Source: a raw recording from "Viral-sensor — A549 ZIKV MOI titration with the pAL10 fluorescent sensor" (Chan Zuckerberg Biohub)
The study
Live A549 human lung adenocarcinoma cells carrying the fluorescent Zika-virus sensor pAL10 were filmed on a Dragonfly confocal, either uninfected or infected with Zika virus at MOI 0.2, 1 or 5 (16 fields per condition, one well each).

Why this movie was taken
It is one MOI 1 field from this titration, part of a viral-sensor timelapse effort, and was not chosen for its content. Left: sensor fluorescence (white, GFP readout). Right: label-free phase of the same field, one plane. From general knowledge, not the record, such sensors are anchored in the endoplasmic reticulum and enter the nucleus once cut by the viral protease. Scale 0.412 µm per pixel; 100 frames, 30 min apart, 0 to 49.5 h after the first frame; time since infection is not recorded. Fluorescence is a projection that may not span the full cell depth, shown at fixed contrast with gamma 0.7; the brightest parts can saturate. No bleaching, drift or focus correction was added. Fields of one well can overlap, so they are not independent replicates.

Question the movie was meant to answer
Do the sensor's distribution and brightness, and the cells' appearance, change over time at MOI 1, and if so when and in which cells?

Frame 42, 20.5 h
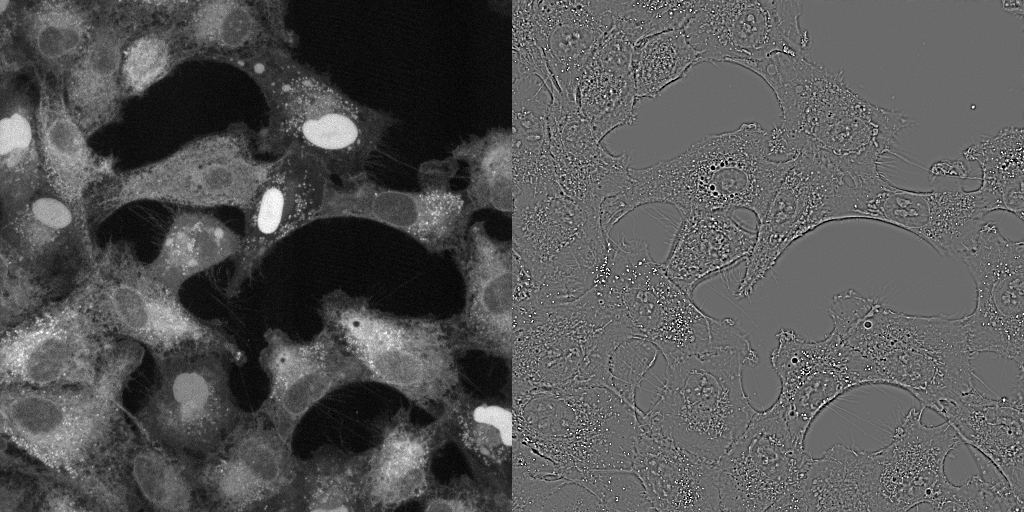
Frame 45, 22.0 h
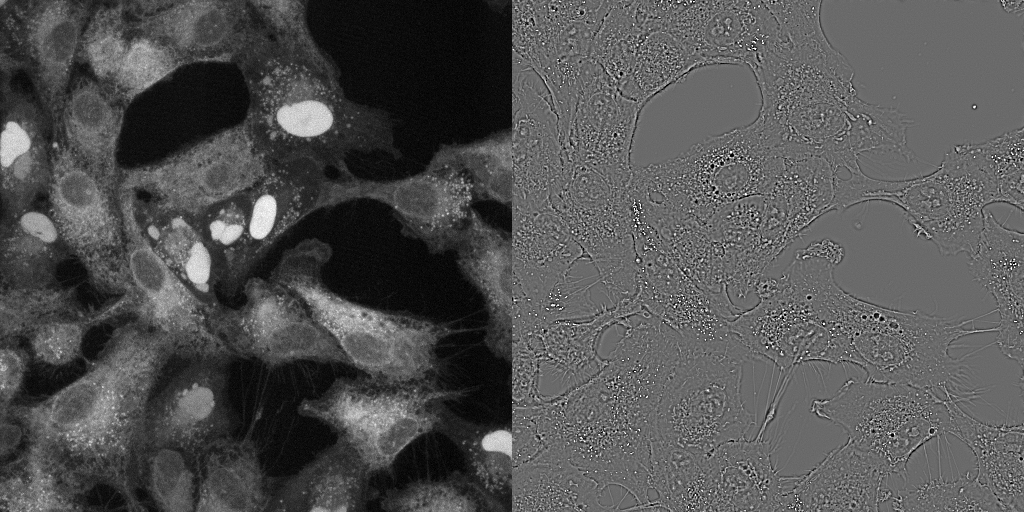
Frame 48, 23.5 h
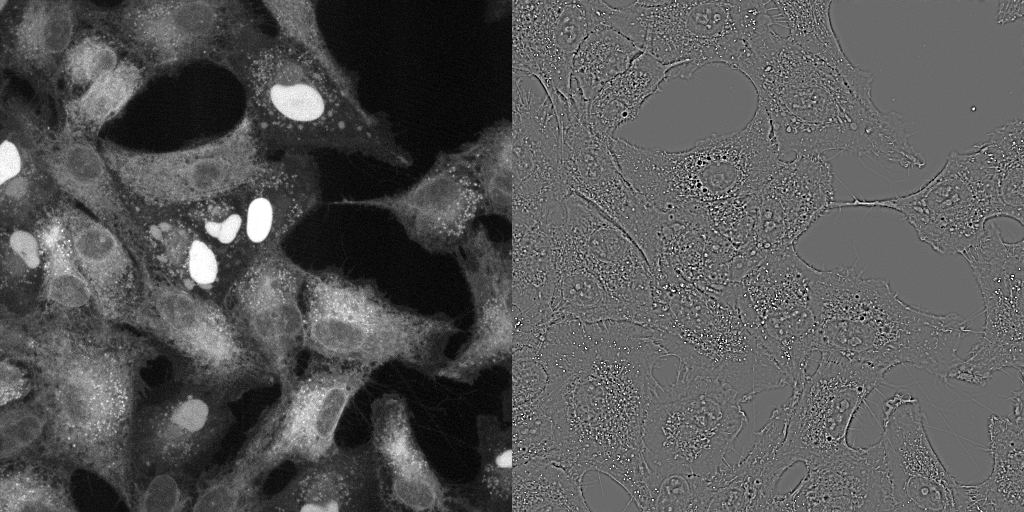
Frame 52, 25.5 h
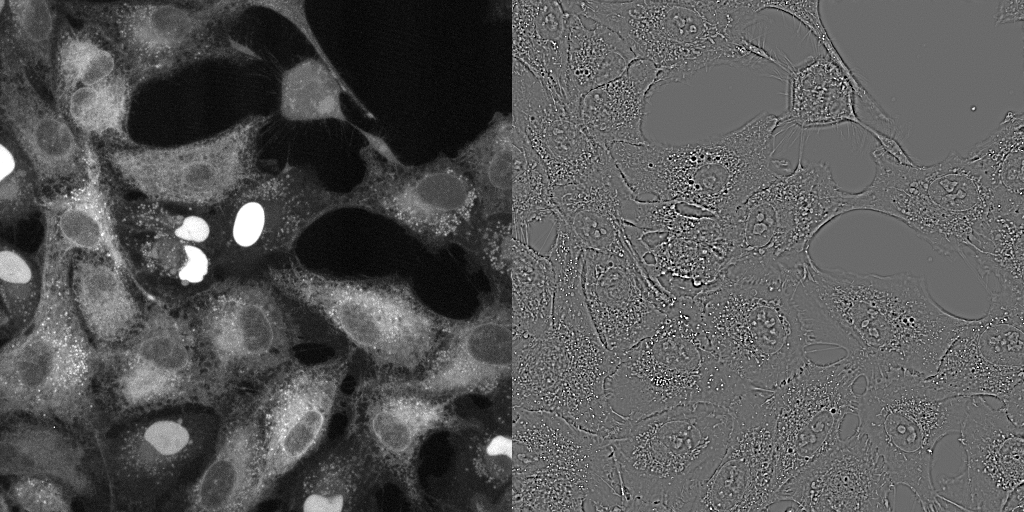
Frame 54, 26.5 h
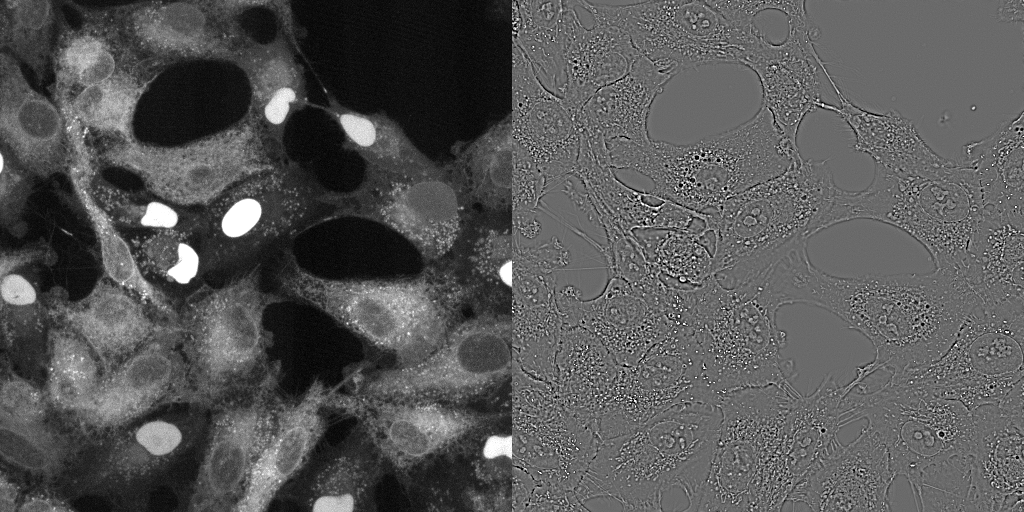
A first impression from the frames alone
Two converted sisters die almost together after separating, while an earlier-converted undivided cell lives on. Seen: both daughters retain nuclear sensor at 32.5 h, and by 33-33.5 h both have lost or fragmented it and bleb in phase, although they lie apart. The first responder, converted earlier and touching one of them, survives to the end. Known: sister cells often share apoptosis timing through inherited protein levels. Inference: death timing may be set by the mother's state or by mitosis during infection rather than by time since conversion. This is one sister pair.

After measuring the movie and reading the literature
Infected sister cells sometimes die at the same moment
Two daughters of one Zika-infected cell drifted about 43 µm apart and then began to break up within the same half hour; across three fields of one well, 3 of 5 sister pairs that could be judged did this and 2 did not, and the 3 were all noticed because they coincided.

The test that would decide this, every sister pair against unrelated cells matched for conversion time, was not run. What follows is a confirmed event and a small count.

Zika-infected A549 cells show themselves here when the sensor fills the nucleus. One such cell dispersed its sensor at f40, divided, and gave two daughters with lobed bright nuclei by f44-45. One stayed beside an oval undivided cell; the other moved until they were about 43 µm apart. At f66 both nuclei were present; at f67 one was gone, the other in pieces, and both cells blebbed. The oval neighbour lasted to f100, though by threshold it converted within a frame of the mother. The synchrony concerns final breakdown only: the right daughter had been rounded, with a shrinking nucleus, for hours, and the left took two frames longer to finish.

Projection does not explain it. A rounding nucleus could leave the projected depth, but label-free phase shows both cells blebbing while field brightness and contrast stayed steady, with no repeated frames. Thirty-minute sampling limits the claim to 'same half hour', saturation hides differences in sensor level, and field edges cut off two pairs.

I found seven sister pairs in three MOI 1 fields of one well; five could be judged. Three of five broke down in the same frame: this pair; a pair about 94 µm apart whose mother divided about 6 h before either daughter converted; and a touching pair. Two of five did not: sisters that converted together parted by at least 6 h, others by at least 4 h. All three concordant pairs came to notice because they coincided. By hand count none of about 25 non-sister pairs died in the same frame and four within one frame, but that count reuses cells and omits survivors.

Inherited similarity between sisters fits best, at about even odds; chance with selection is close behind. Mitosis during infection as the clock is weakened by the mother that divided before conversion and by long-lived daughters of converted mothers. Causes are inferred throughout: there is no caspase, viral-load or chromatin label.

The record has no paper. The nearest result opened is correlated sister death after vincristine (PMC6303304); apparently cell-autonomous death after reporter conversion is known for Zika in A549 (PMC5850402). Only the combination is left as new, after short searches.

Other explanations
1. Chance plus selection of striking pairs, about 33%. For: all 3 concordant pairs were noticed by coincidence; 2 of 5 discordant; deaths cluster at f85-92 in other5. Against: two concordant pairs were well apart, and 0 of about 25 non-sister pairs shared a frame.
2. Damage from mitosis during infection, the first reader's alternative, about 10%. For: lobed daughter nuclei. Against: the other2 pair's mother divided before conversion; in other5, daughters of converted mothers lived 11-21 h and one to the end; the main f51-53 pair showed no death for at least 15 h. No mitotic block was tested.
3. Local signal between dying cells, about 6%. For: neighbouring deaths at f88-92 in other5; the other5 concordant pair touched. Against: the responder beside the dying main sister, and a converted cell between the other2 sisters, survived.
4. Imaging artefact, about 1%. The fluorescence projection may miss depth, so a rounding cell's nucleus could leave it; but phase shows blebbing independently, in both cells, with steady field statistics.

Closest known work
Nearest: PMC6303304 (opened in passages): leukaemia cells in micro-trenches; sister times-to-death after vincristine strongly correlated. Same: sister death times by time-lapse. Different: drug, not virus; non-adherent cells.
PMC5850402 (opened in passages): ZIKV NS4B/NS5-cleavable NLS-GFP reporter in A549; over 50% of cells die within 16 h of nuclear translocation, about 80% by 40 h, apparently cell-autonomously. Same: virus, cell line, type of readout, death after conversion. Different: the returned passages do not treat lineage. It makes death at about 19 h, and one long survivor, ordinary.
PMC5180086 (abstract only): Zika causes mitotic abnormalities and apoptosis in neural progenitors.
PMC3899331 (abstract only): time-lapse of HIV-1 Vpr G2 arrest and apoptosis.
PMC6848270 (abstract only): TRAIL resistance reported as non-heritable.
Recalled lead, not retrieved: HeLa sisters dying synchronously after TRAIL, decorrelating with time.
Left as new: only the setting, a few sister pairs in Zika infection.

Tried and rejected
Automatic tracking broke at divisions and low sensor, and the left sister's track jumped to another object after death; lineages and death frames were settled by eye.
other2 pair dying at f79-80 looked like one binucleate cell; not counted as sisters.
other3: bright neighbours converted separately; the cell lost at f65-66 rounded without visible division.
main lower right: one cell with a lobed nucleus, not two sisters.
other9: two converted cells of unknown parentage, one dying at about f78, one alive to f100; not counted.
The other2 f62 double death was first taken as an unrelated control; tracing back showed sisters.
main converted cell lost near f97-98 was not strip-checked and is left out of the comparison.
Fixed-window phase texture did not mark a shared onset: the right window was already high from f60-62, the left rose at f64-68.
Correction to my first draft: I had called the other5 concordant pair found without bias; it too was first seen as a co-death.
Not run: matched-pair statistics, other fields and MOI 5, MOI-matched controls, caspase label.

